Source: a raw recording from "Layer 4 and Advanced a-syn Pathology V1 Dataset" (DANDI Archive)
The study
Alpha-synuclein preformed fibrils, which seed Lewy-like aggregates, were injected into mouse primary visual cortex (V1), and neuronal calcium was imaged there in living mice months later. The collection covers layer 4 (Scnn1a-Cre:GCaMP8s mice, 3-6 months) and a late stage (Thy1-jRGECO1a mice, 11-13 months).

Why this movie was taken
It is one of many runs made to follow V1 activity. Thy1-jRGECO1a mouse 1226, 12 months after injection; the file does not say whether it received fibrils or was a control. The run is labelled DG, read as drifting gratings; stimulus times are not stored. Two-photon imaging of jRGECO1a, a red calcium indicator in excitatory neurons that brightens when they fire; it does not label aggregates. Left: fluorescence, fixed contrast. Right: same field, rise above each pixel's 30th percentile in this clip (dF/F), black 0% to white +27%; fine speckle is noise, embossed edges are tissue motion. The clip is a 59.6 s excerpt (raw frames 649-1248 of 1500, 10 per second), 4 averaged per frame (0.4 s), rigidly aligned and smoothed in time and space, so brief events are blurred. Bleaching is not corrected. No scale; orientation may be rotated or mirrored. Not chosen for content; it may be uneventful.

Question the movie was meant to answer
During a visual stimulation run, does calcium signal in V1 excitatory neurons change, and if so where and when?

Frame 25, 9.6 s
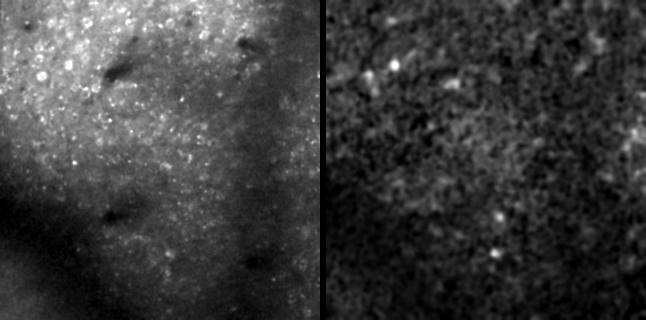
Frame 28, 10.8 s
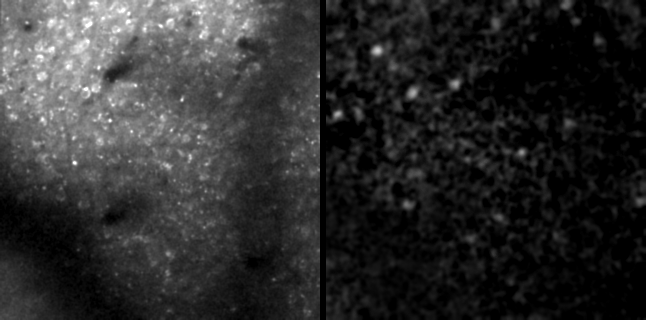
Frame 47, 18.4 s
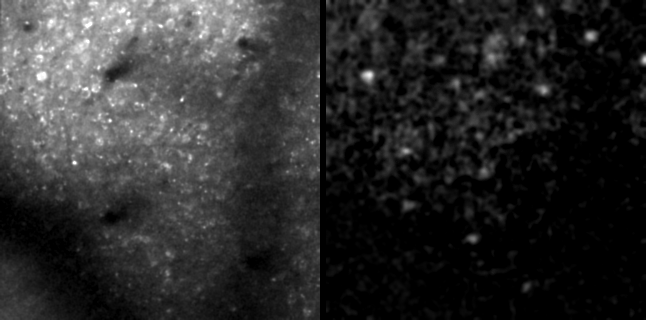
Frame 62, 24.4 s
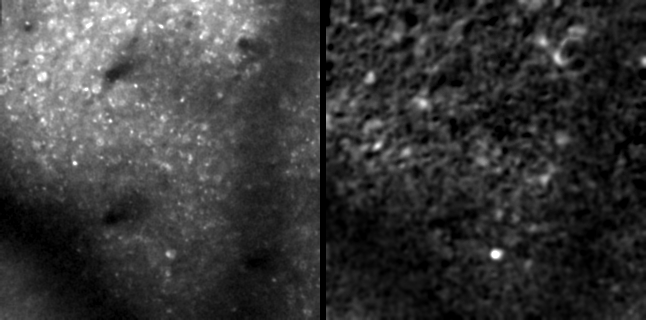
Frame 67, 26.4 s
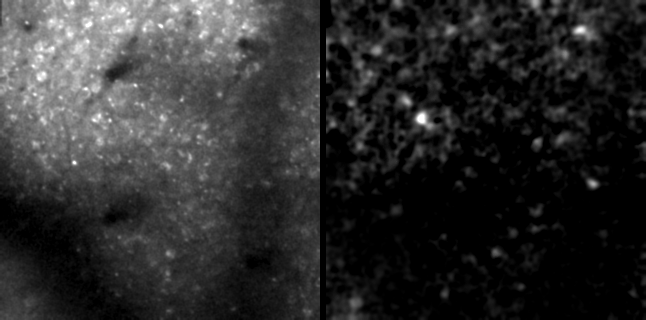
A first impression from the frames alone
A fixed group of three upper-left neurons recurs, recombines and changes firing order. Seen: matched by eye in the close-ups, three somata occupy the same positions through the clip. I call them B (nearest the gap), A (left and below) and C (uppermost). B and A fire at 9.6-10.0 s, with C bright at 10.8 s. A and B belong to the tight cluster at 15.2 s. All three are raised at 22.0 s and again at 46.8 s. B and C fire without A at 50.8 s. B also fires alone at 11.6 s and at 34.0 s without A or C, and A is bright alone at 16.8 and 48.8-49.2 s. The earlier notes treat most of these as separate cells. Order varies: B precedes C near 10 s and at 50.0-50.8 s, but C dims before B at 47.2 s. Known: mouse V1 tuning is mostly salt-and-pepper, though local functional ensembles are reported. Inference: the cells may share input, tuning or local connections strongly enough to co-fire often, while each keeps independent drive. The variable order argues against a simple chain. Caveat: this is the brightest region, where events are easiest to detect.

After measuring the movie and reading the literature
Three neighbouring visual neurons sometimes fire together
Three neighbouring nerve cells in a mouse's visual cortex brightened at the same time in four short moments of a one-minute recording, modestly more than chance predicts, and at other times fired singly or in pairs in varying order, as expected of cells that share only some of their drive.

What cannot be tested comes first: without stimulus times, grey-screen runs, the full raw recording or injection status, the cause of the co-firing is unknown.

What is seen is sound. Three somata keep fixed positions and give distinct calcium transients at the times the first reader listed. All three overlap in 4 moments, near 15, 22, 47 and 51 s. That is 4 of A's 15 active runs, 4 of B's 8 and 4 of C's 10; alone among the three they fire in 8, 3 and 3 runs. One detail narrows: B and C do peak without A at 50.8 s, but A rises weakly one frame later. Other cells join at 15 s, so the trio is not a closed group.

Calling it a group is weaker. Three-way overlap is 7 frames against 2.1 expected when traces are shifted by whole 4 s cycles (p=0.013), and P=0.01 after allowing for the best of 18 local triples. Against this, overlap of two or more cells is exactly at chance, and A and B are uncorrelated. The corrected excess disappears at thresholds of 8 and above and at two of three left-panel thresholds, and with one of three trial boundaries. Uncorrected, it is weaker without the 22 s moment (p=0.061), in the first half alone (0.12), and after heavier smoothing (0.10-0.12).

The order of B and C varies: B first in 3 of 5 events, C first in 2, each outside a noise-only range. Three lags are shorter than one displayed frame, so only B's two leads of about 0.6-0.8 s are comfortable. This opposes a rigid chain.

Could processing have made it? Motion, focus and optical cross-talk do not. The 0.4 s averaging plus temporal smoothing widens transients and can turn near-coincidence into overlap; the shifted nulls carry the same smoothing, so it does not explain the excess, but true simultaneity and sub-frame order are beyond this clip. Peaks clip. The excerpt is 600 of 1500 raw frames, so rates and significance may differ in the whole run.

The simplest account is inferred: partly shared visual drive and general activity, with separate tuning. B and C prefer one part of a 4 s cycle, A does not. Chance selection is the main rival. No local triple exceeded chance in 0 of 3 testable movies.

No source paper was found. The nearest paper opened, PMC8376248, already describes V1 ensembles with changing membership, and PMC4974656 weak local tuning similarity. The observation is real but ordinary.

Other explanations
1. Chance coincidence among active cells picked by eye (about 30%). For: A is active 31% of the time; two-or-more overlap equals chance; 16% of local triples have equal or higher mean correlation; threshold, boundary and smoothing dependence. Against: best of 18 local triples, corrected P=0.01; dropping any one 4 s block leaves p between 0.005 and 0.061.
2. A true local ensemble or recurrent connection beyond shared stimulus and state (about 8%). For: excess survives cycle shifts and count-preserving control. Against: whole-cycle shifts also scramble stimulus identity, so shared tuning remains open; A-B correlation is zero; no distance trend in this field (0.014 at 12-25 px, 0.031 at 25-45, 0.020 at 80-160); 0 of 3 movies repeat it.
3. Motion, focus, neuropil, optical cross-talk or processing (about 2%). Against: small shifts, flat control structures, no cross-talk, and the smoothing is present equally in the shifted nulls.
4. Fixed firing chain: opposed by B first in 3 of 5 and C first in 2 of 5 events.
5. Fibril-related hypersynchrony: untestable, injection status unknown.

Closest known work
Nearest opened: PMC8376248 (passages read). Mouse visual cortex layer 2/3 ensembles from circular-shift coactivity; membership partly turns over across sessions and some neurons belong to more than one ensemble. Same: recombining coactive V1 neurons, shift nulls. Differs: whole-population ensembles over weeks, GCaMP, no fibrils; firing order not in the passages read. Left as new: only an untested within-triple order change in one minute of one mouse of unknown treatment.
PMC4974656 (passages read): nearby mouse V1 neurons are weakly but significantly similar in tuning (length constant about 40 um). Differs: tuning measured; here stimulus and scale are unknown.
PMC4338011 (passages read): V1 pairwise calcium correlations are weak and fall slightly with distance, also during stimulation. Differs: many pairs, awake versus isoflurane.
PMC8643497 (passages read): striatal fibrils raise pairwise correlation in S1 during whisking, not while stationary. Differs: S1, with controls.
Abstract in search only: PMC5078743 (weak minicolumn-scale orientation clustering), PMC5746254 (stronger local connections between similarly responding neurons), PMC6181368 (Thy1-jRGECO1a lines).

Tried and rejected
Pairwise correlation as proof of a group: A-B 0.01, A-C 0.19, B-C 0.32, none beyond the cycle-preserving null; removing the mean 4 s response lowers B-C from 0.38 to 0.25 (left panel).
Repeating stimulus sequence: main-movie population repeats are diffuse (best lags 20, 36, 44 s); A's own 31-32 s repeat is 0.45, p=0.036, post hoc. Too weak to assign stimuli.
Left-panel traces alone: saturated, and a 4-MAD rule finds no A events because A is active too often.
Motion or focus: rejected. Cross-talk: rejected. Matching cells in other mouse-1226 movies: no match by eye. Stricter local-versus-distant triples: only 5 local triples, uninformative.
A 4.0 s rhythm in every movie: not so; it leads the spectrum in three other mice, but rec_16238633 is led by 2.0 s and rec_16238641 by 12 s, both mouse 1226.

